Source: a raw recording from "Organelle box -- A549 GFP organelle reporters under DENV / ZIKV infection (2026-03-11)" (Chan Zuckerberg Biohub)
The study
Live A549 human lung adenocarcinoma cells, each well carrying one GFP-tagged organelle marker, were imaged in 3D every 6 h on a spinning-disk confocal in two uninfected wells, one Dengue-virus well and one Zika-virus well. Filming began a few hours after virus was added to the infected wells; the dose is not given.

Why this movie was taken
It is one of 18 uninfected control fields (wells A1 and B1) for this marker, for comparison with 9 Dengue and 9 Zika fields. This one is from well A1. Left: GFP-tagged MAP1LC3B, a marker for autophagosomes, as a maximum projection that may not span the cells' whole depth, shown with gamma 0.7; the brightest parts can saturate. Right: label-free phase of the same field, one plane. There are only 4 frames, at 0, 6, 12 and 18 h after the first, so cells can move, divide or detach unseen between them. Scale 0.353 µm per pixel; fluorescence is reduced in size. Contrast is fixed across the movies of this marker. Bleaching, drift and focus are not corrected. The machine-predicted nucleus and membrane channels are not shown. Fields of one well may overlap and are not independent replicates. The field was not chosen for what it shows and may be uneventful.

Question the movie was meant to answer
Without virus, how do the GFP-MAP1LC3B signal and its distribution, and the cells' number, shape and position, compare across the four time points, if they change at all?

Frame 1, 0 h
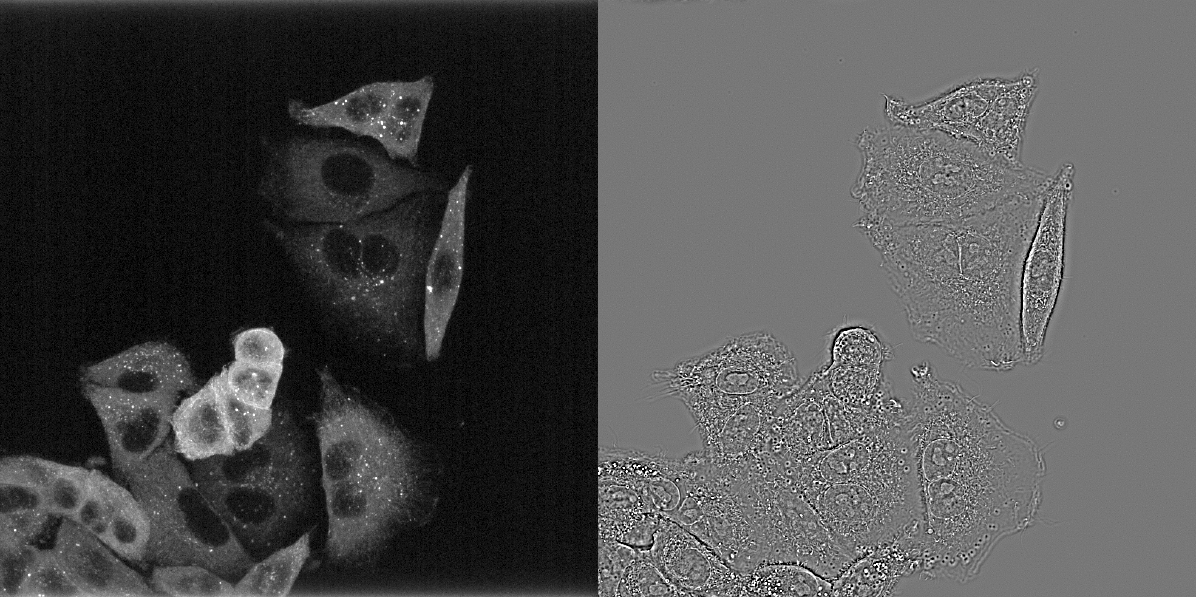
Adherent A549 lung carcinoma cells are running basal autophagy, without virus. MAP1LC3B normally exists as a soluble cytosolic pool. When autophagy is initiated, conjugation enzymes attach it to phosphatidylethanolamine on growing phagophores, so autophagosomes appear as puncta until they fuse with lysosomes, where acid quenches GFP and proteases degrade the cargo. Puncta number therefore reflects the balance of formation and clearance, and can rise if either changes. Flaviviruses are known to engage this pathway; this control asks how much LC3 and the cells vary by themselves over 18 h.

At this first time point most LC3 is diffuse in the cytoplasm, with nuclei darker, and most cells also hold scattered puncta, from a few to dozens, consistent with modest autophagosome turnover. Cells differ strongly: a compact cluster of about four cells is far brighter than its neighbours, with strong signal along its borders. This probably combines higher expression with greater cell height in the projection; true membrane enrichment is possible. Broad, thinly spread cells look dim, and some appear to contain two nuclei, either binucleate or closely apposed daughters. The cells form two loose islands with ample free substrate, leaving room for spreading, migration and division.

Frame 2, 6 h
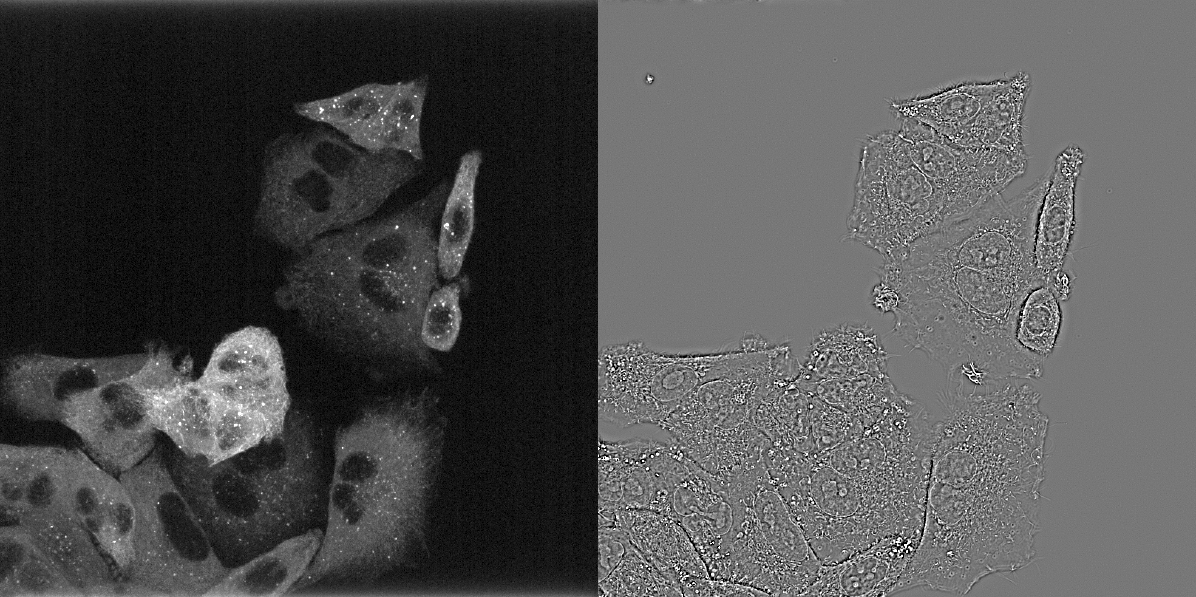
The uninfected cells keep proliferating and spreading while basal autophagy stays broadly modest. The spindle-shaped cell beside the upper island has been replaced by two shorter cells lying end to end, each with its own nucleus, so it most likely divided between frames. The broad, dim cell that had one large nucleus now has two, suggesting another mitosis, though whether its cytoplasm has separated is unclear.

The bright LC3 cluster has flattened: its rounded uppermost cell has spread, and the strong borders have softened into a more even, faintly fibrous signal with clearer puncta. This favours cell height over membrane enrichment as the main cause of the earlier bright borders. The clearer puncta could reflect more autophagosomes or simply thinner cytoplasm. Its left-hand neighbours have moved and extended onto free substrate, probably by lamellipodial crawling.

Elsewhere puncta remain scattered, with no field-wide LC3 surge. The large cell at the lower island's right edge still holds paired nuclei in one apparent cytoplasm, favouring true binucleation.

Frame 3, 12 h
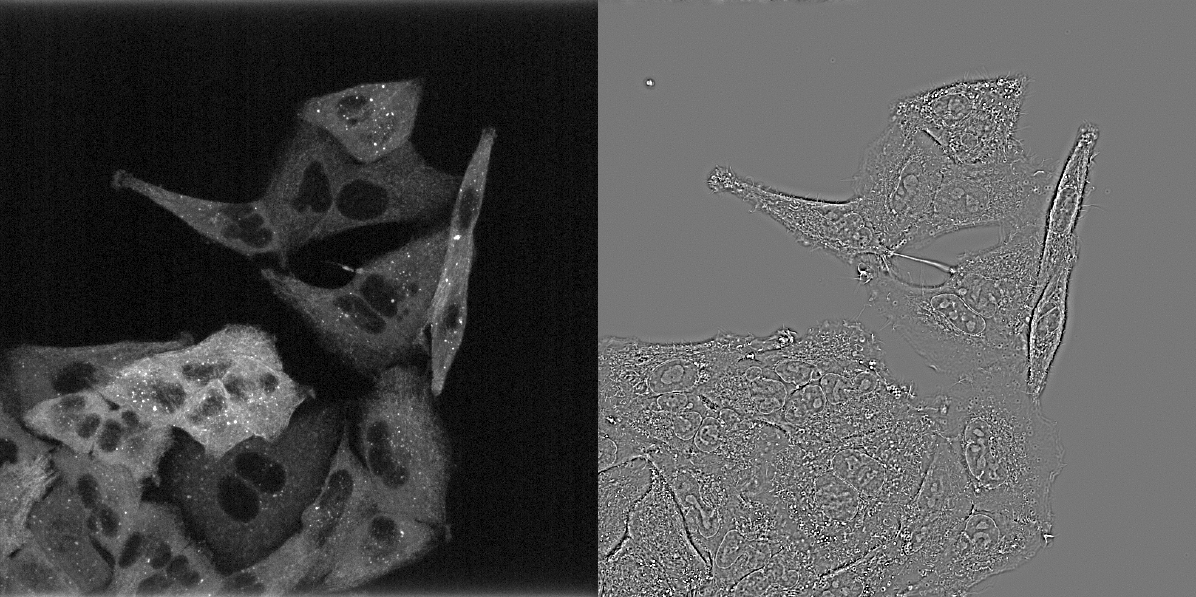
The uninfected cells keep dividing and are remodelling their shape and contacts, while autophagy stays near its basal level. Beside the bright cluster, the cell that had one large nucleus has been replaced by two smaller cells pressed together, with lobed nuclei mirroring each other across the shared border, so it most likely divided between frames.

In the upper island, the pale body with two nuclei has narrowed into a taper, opening a gap. A thin strand, LC3-bright at one end, spans it to the base of an elongated cell with lobed nuclei that reaches far onto free substrate. That cell's origin is unclear after 6 h unseen; the strand is probably a retraction fibre, or perhaps a bridge left by a division. The seam between the tapered body's touching nuclei does not show whether they share one cell, because the dim cell below the bright cluster has a similar seam between its own. The two short cells have lengthened and slid partly alongside each other. The lower island's right-edge cell has crept up to meet the upper island; its nuclei, one round and one bilobed, are pressed together, still compatible with binucleation.

The bright cluster covers about a fifth more area while its mean signal is about a sixth lower, consistent with thinning, although one internal border stays bright. Its puncta persist at similar density, as do sparse ones elsewhere, so there is no evident autophagosome build-up; flux itself is not measured.

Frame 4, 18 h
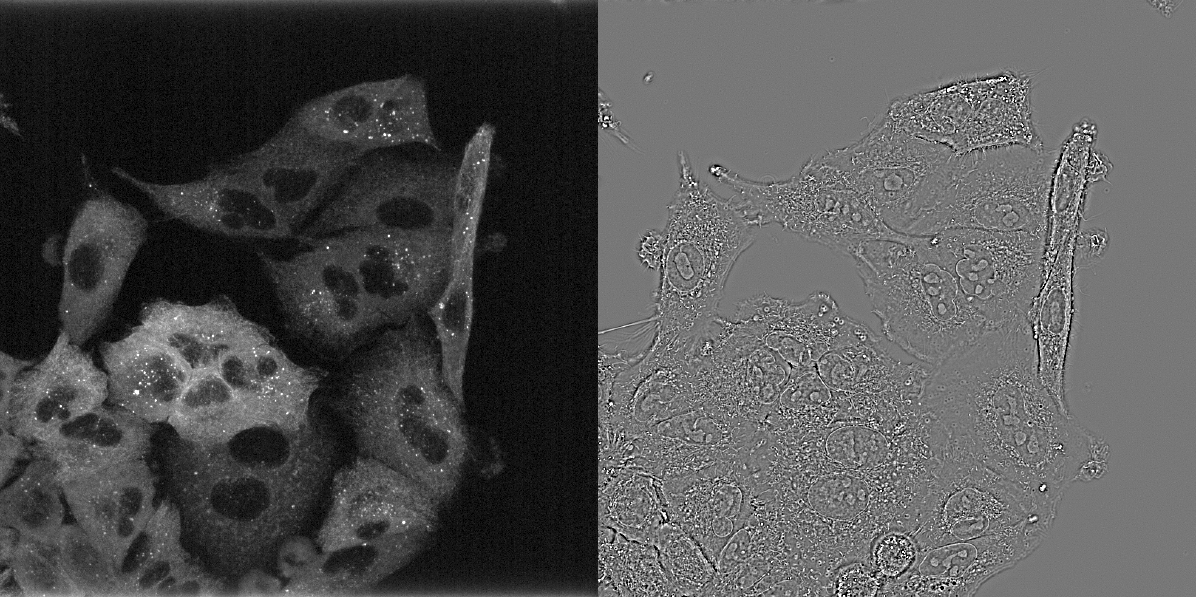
The uninfected cells keep migrating and rebuilding contacts, while LC3 remains mostly diffuse with scattered puncta. A mononucleate cell now stretches from the lower island to the edge of the upper one. It is probably the dim neighbour formerly flattened beside the bright cluster, turned outward by crawling, though 6 h went unseen. The upper island has largely closed its internal gap, and the bridging strand is gone. A border now separates its two pale, well-spaced nuclei, so these are separate cells, as expected if the single-nucleus cell seen at the start divided. In the formerly tapered body, by contrast, two lobed nuclei have parted with no visible border between them, which suggests one binucleate cell; so does the dim cell below the bright cluster, whose nuclei have also moved apart.

The bright cluster has fanned out further, by about 15% in area, with its mean signal lower by a similar fraction, so the same LC3 appears spread more thinly. Its puncta gather near the nuclei, where lysosomes are typically concentrated. They look crisper, but their density is unchanged, so the fainter diffuse background explains this better than a rise in autophagosomes.

Two adjoining rounded cells have appeared at the lower island's bottom edge, one partly out of view. The complete one shows no nuclear outline in phase and an irregular LC3-poor centre, so it could be mitotic, with condensed chromatin, or dying. Small, weakly LC3-positive bodies at cell margins are possibly apoptotic fragments. Thus shape and contacts vary considerably without virus, with no field-wide LC3 surge.

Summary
Uninfected A549 cells grow as motile epithelial islands while basal autophagy turns over cytoplasm. LC3 normally moves from a soluble pool onto forming autophagosomes, and its puncta fade as these fuse with acidic, degradative lysosomes.

At 0 h most LC3 was diffuse with scattered puncta, in two islands separated by free substrate. A compact cluster of about four cells was far brighter than its neighbours. By 6 h the spindle cell had been replaced by two shorter cells, a pale cell with one nucleus held two, and the cluster was flattening. By 12 h a cell beside the cluster had been replaced by two with mirrored lobed nuclei, the upper island had opened a gap spanned by a thin strand, and the lower island had spread to meet the upper one on its right side. By 18 h the gap had largely closed, a border separated the two pale nuclei, a cell reached from the lower island to the upper one, and two rounded cells, mitotic or dying, had appeared. Puncta remained scattered or gathered near nuclei, without a field-wide LC3 surge.

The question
The movie answers this partly. LC3 distribution stays broadly similar across all four frames: diffuse cytoplasm, darker nuclei and variable puncta. Puncta per cell area do not rise, here or in two other control fields, one from the second well. The clearest change is in the bright cluster, whose area roughly doubles over 18 h. Its mean signal holds to 6 h and then falls by almost a third as the same total spreads out, while its puncta keep pace with area. Its edges lose their extra brightness by 6 h, but an internal border stays bright. Crisper puncta at 18 h therefore probably reflect a fainter background, not more autophagy. Cell number in view rises, with two probable divisions between 0 and 6 h and at least one between 6 and 12 h; entry across the field edge also contributes. The LC3-labelled cells go from about 30% to 46% of the field. Shape and position change strongly, especially at 12 and 18 h. Flux, exact lineages and well-level variation cannot be judged from one field.

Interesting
1. The cluster remains brighter than its neighbours for 18 h, even after flattening. It may be a family inheriting high reporter expression; persistence is clear, kinship is a guess. Frequent imaging with lineage tracking and reporter quantification would test this, and a lipidation-deficient LC3 mutant would show whether its puncta are autophagosomes or overexpression aggregates.

2. Paired nuclei are present from 0 h, and lobed ones become conspicuous at 12 and 18 h, including in probable new daughters; other control fields show both. This could reflect failed cytokinesis, abnormal mitosis or nuclear deformation during spreading. I am fairly sure of the shapes, unsure of the cause. Light damage during filming cannot explain the pairs already there in the first frame. DNA, lamin and membrane labels with imaging every few minutes, plus unilluminated controls, would separate these causes.

3. Small, weakly LC3-positive bodies sit at cell margins from 6 h, notably at 18 h. They may be apoptotic fragments, blebs or material shed during retraction; confidence is low. Annexin V, a caspase reporter and a membrane label, with faster imaging, would distinguish them.

